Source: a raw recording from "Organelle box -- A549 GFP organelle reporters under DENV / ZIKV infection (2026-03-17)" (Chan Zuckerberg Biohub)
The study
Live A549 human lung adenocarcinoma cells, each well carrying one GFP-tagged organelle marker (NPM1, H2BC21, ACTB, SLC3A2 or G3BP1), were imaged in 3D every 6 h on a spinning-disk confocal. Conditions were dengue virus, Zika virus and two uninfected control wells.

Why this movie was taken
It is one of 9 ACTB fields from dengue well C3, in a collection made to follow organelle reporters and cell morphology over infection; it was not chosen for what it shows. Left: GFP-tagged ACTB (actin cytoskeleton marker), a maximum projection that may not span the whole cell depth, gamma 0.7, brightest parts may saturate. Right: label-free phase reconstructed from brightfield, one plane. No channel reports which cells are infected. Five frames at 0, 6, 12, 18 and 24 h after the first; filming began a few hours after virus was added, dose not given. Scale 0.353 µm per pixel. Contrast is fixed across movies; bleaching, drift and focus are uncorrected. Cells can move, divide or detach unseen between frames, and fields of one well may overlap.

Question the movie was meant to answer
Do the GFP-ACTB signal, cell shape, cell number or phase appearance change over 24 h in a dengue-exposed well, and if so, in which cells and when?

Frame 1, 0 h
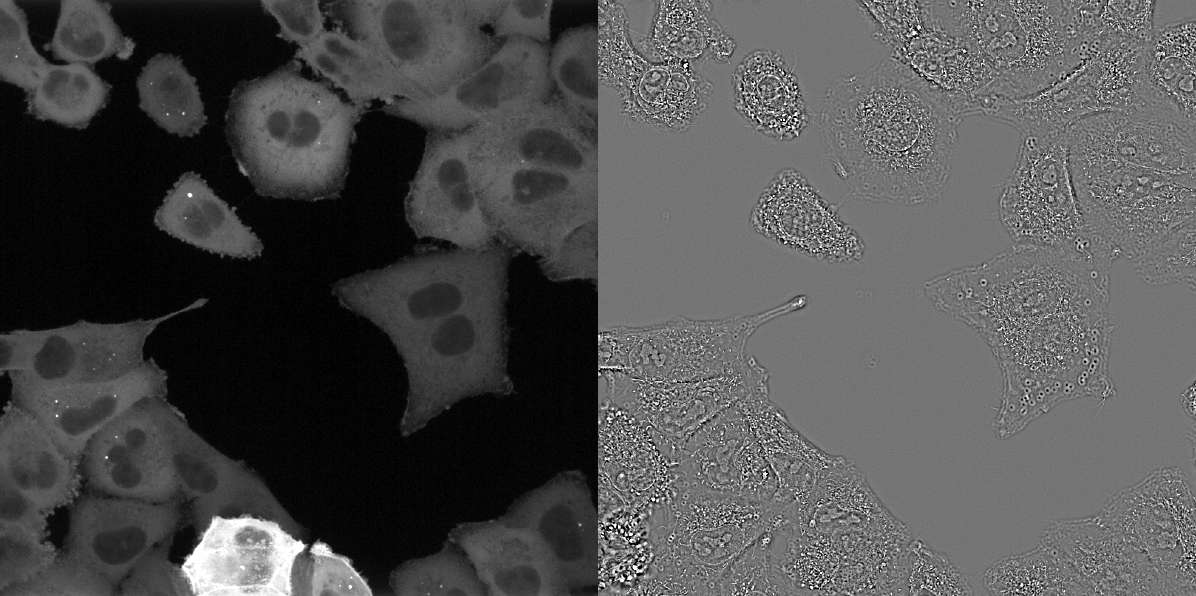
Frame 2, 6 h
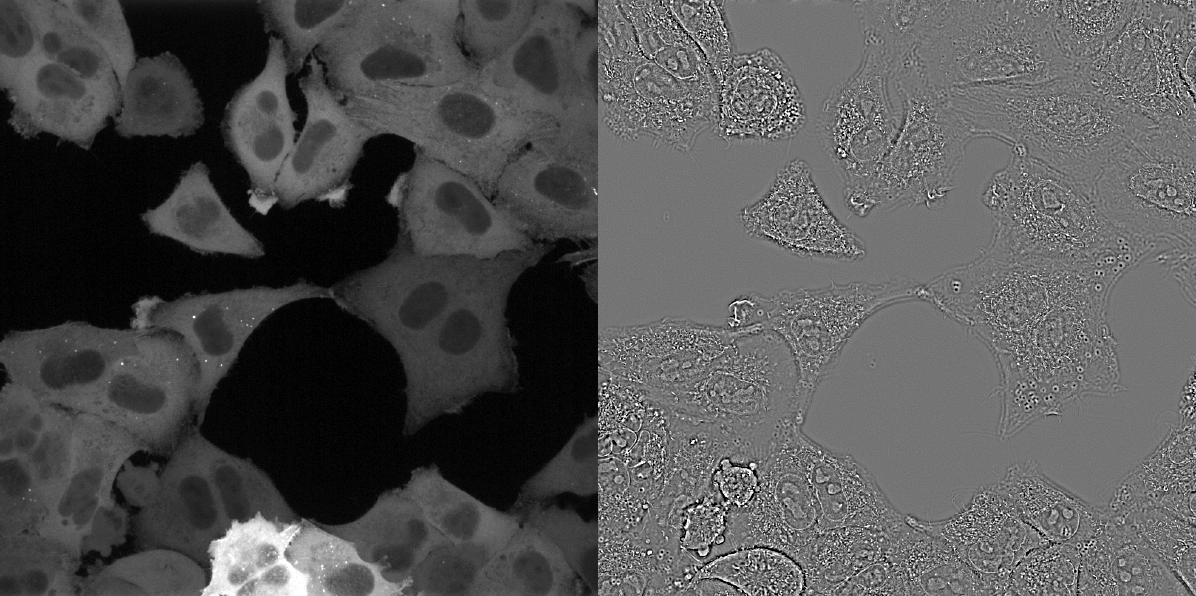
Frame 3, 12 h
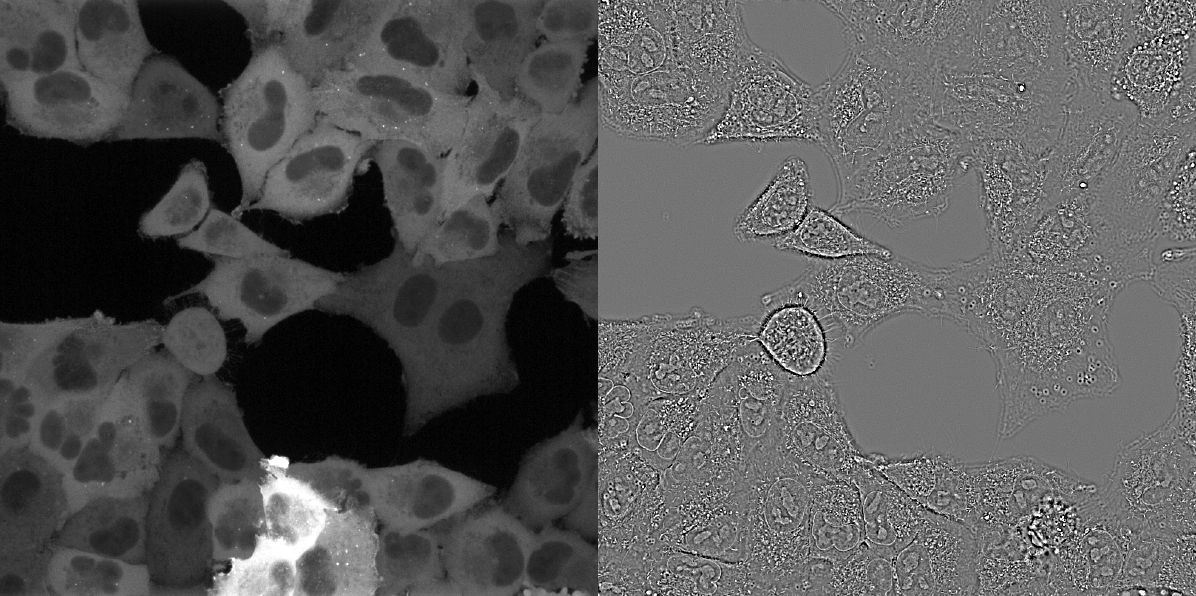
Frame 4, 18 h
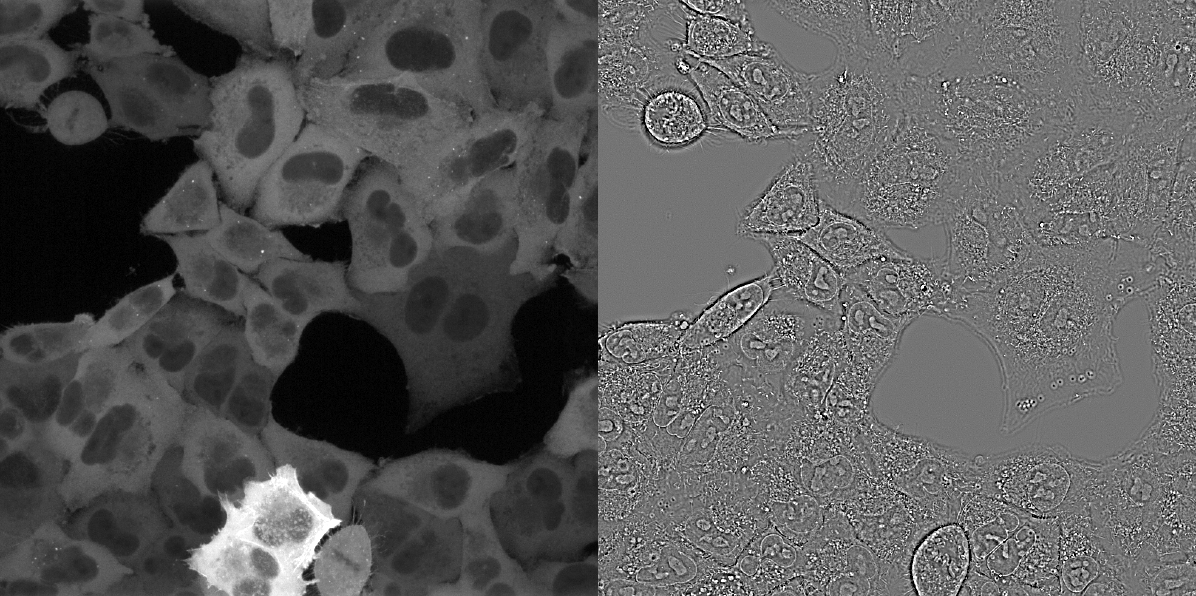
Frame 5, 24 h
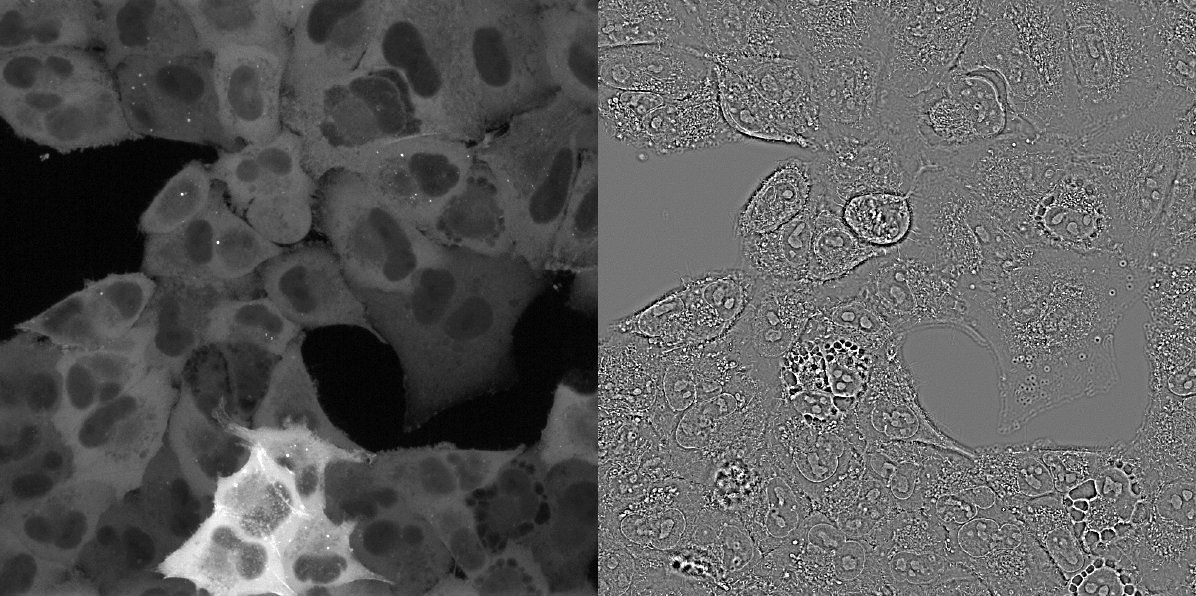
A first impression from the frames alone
A probable sister pair vacuolates together, within about 12 h of its likely birth. Seen: one dim cell at 12 h occupies the place where two dim, mirror-like cells share a straight border at 18 h. At 24 h a pair displaced from the gap is vacuolated in both members, while adjacent cells are spared. Inference: if they are sisters, the vacuolating state was probably set before or at division and inherited, for example as viral RNA, replication membranes or stress. Division might also trigger or accelerate it. Kinship is inferred from position and dimness across 6 h gaps.

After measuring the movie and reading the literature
Adjacent cell pair vacuolates together, kinship unproven
In one dengue-exposed field, two touching cells that may be newly born sisters filled with bubble-like vacuoles between 18 and 24 h, but at least two of the field's five affected cells did so with no division seen, so inheritance from a mother cell is not shown.

What cannot be tested comes first: kinship and inheritance need minutes-spaced tracking, an infection marker and many sister and non-sister pairs. This movie has five frames, no marker and one pair.

The sequence itself is there. A dim flat cell at the left of the gap at 12 h is followed at 18 h by two dim, compact cells facing each other across a straight border. By 24 h two cells in almost the same place, sharing a straight wall, are packed with dark round inclusions, while adjoining cells are spared. None are visible in the pair at 18 h.

The projection could not easily create this: phase is one plane, and it shows both the wall and the inclusions, with matching dark spots in GFP. But the maximum projection mixes cell height with brightness, which weakens the GFP argument for kinship, and 6 h sampling hides the division itself.

Sisterhood is probable at best. The pair's GFP (100-142) roughly matches the 12 h dim cell (133-158), but also a second dim cell (106-139 at 18 h). A rounded cell at 12 h (198-205) lies equally close and is another possible mother. Two dim nuclei side by side at 6 h allow a pair of mere neighbours.

Five of 56 hand-marked cells are vacuolated at 24 h. Two of the five appear as one cell at 12, 18 and 24 h, one with a recognisable lobed nucleus. Recent division is therefore not required in those two, unless a sister left unseen. The lobed cell touches another vacuolated cell of different GFP, probably not its recent sister: one such pair is as concordant as the claimed sisters. With random labels at least one touching pair occurs in 46% of trials; the two observed have P=0.09, which leans toward local clustering and is reported as evidence against pure chance.

Dark-blob counts jump at 24 h here (5 to 44) and in one Zika field (11 to 42), little in one further dengue field, not in another, and not in two uninfected fields. With one or two wells per condition, a viral cause is not established, and the origin of the vacuoles is untested.

The record has no paper. The nearest paper opened, PMC9555206, describes Zika-induced vacuoles in neural progenitors; nothing read there concerns sisters. What is left is a single suggestive pair. Shown: two touching cells vacuolated within the same 6 h. Inferred: that they are sisters. Not shown: inheritance, or triggering by division. Imaging every 10-15 min with an infection reporter, comparing sisters with equally close non-sisters, would decide.

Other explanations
(1) Both daughters inherited a shared infected or stressed state (about 0.15). For: both change in one 6 h interval. Against: 1 probable non-sister touching pair of 2 touching pairs is equally concordant; no infection marker.
(2) Local spread or shared local exposure (about 0.15). For: 2 touching pairs among 5 cells, P=0.09. Against: other touching neighbours of the pair are spared.
(3) Division triggers or speeds vacuolation (under 0.05). Against as a requirement: 2 of 5 vacuolated cells show no division over 12 h. Acceleration is untested. Bright compact cells beside the pair at 18 h (near 222,280 and 265,315) may be another new pair and are not vacuolated at 24 h, but that kinship is weak.
(4) The pair are two dim neighbours, not sisters (about 0.35, overlapping the others). For: two dim nuclei lie side by side at 6 h; a second dim cell at 12 h near (183,500) overlaps the pair in GFP. Against: a dim cell still lies there at 18 h.
(5) The mother was the rounded cell at 12 h (195,342); both candidates lie about 60 px (21 um) away. GFP favours the dim cell, but rounding alters projected brightness. The bright cells could equally derive from another bright cell (205-259 at 12 h), so their origin does not settle it.
(6) Imaging artefact: unlikely for the vacuoles, see full report.

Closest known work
Nearest opened: PMC9555206 (passages), Zika-induced vacuoles in human neural progenitors, called a paraptosis signature. Same: cytoplasmic vacuoles in virus-exposed cells. Differs: virus, cell type, and no lineage in the passages read. Left as new: only an anecdote of two touching, possibly sister, A549 cells in a dengue well vacuolating in the same 6 h.
PMC5470047 (Monel 2017, not opened; known through its citation in PMC9555206): massive vacuolization and paraptosis-like death with Zika in HeLa, fibroblasts and astrocytes.
PMC8121593 (abstract only): dengue exposure and vacuolated monocytic phagocytes in blood, TNF-alpha. Same virus, different cells.
PMC9640912 (abstract only): live single-cell ER reporter in dengue infection; a tool, no sisters in the abstract.
PMC6418128 (abstract only): correlated transcription in sister cells; not infection.

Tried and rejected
Phase registration gave meaningless shifts and was dropped. GFP sampling of the giant binucleate cell as a stable reference mostly fell on background and was discarded, so no bleaching reference exists. Distance could not choose between candidate mothers. The blob counter finds large dark vacuoles only, may count halos or debris, and was not scored against hand labels; low counts in DENV_5 and DENV_7 do not prove absence (finely vacuolated cells are visible). Bright round droplets or blebs in controls were not counted as vacuoles. Nuclear area was judged by eye, not measured.

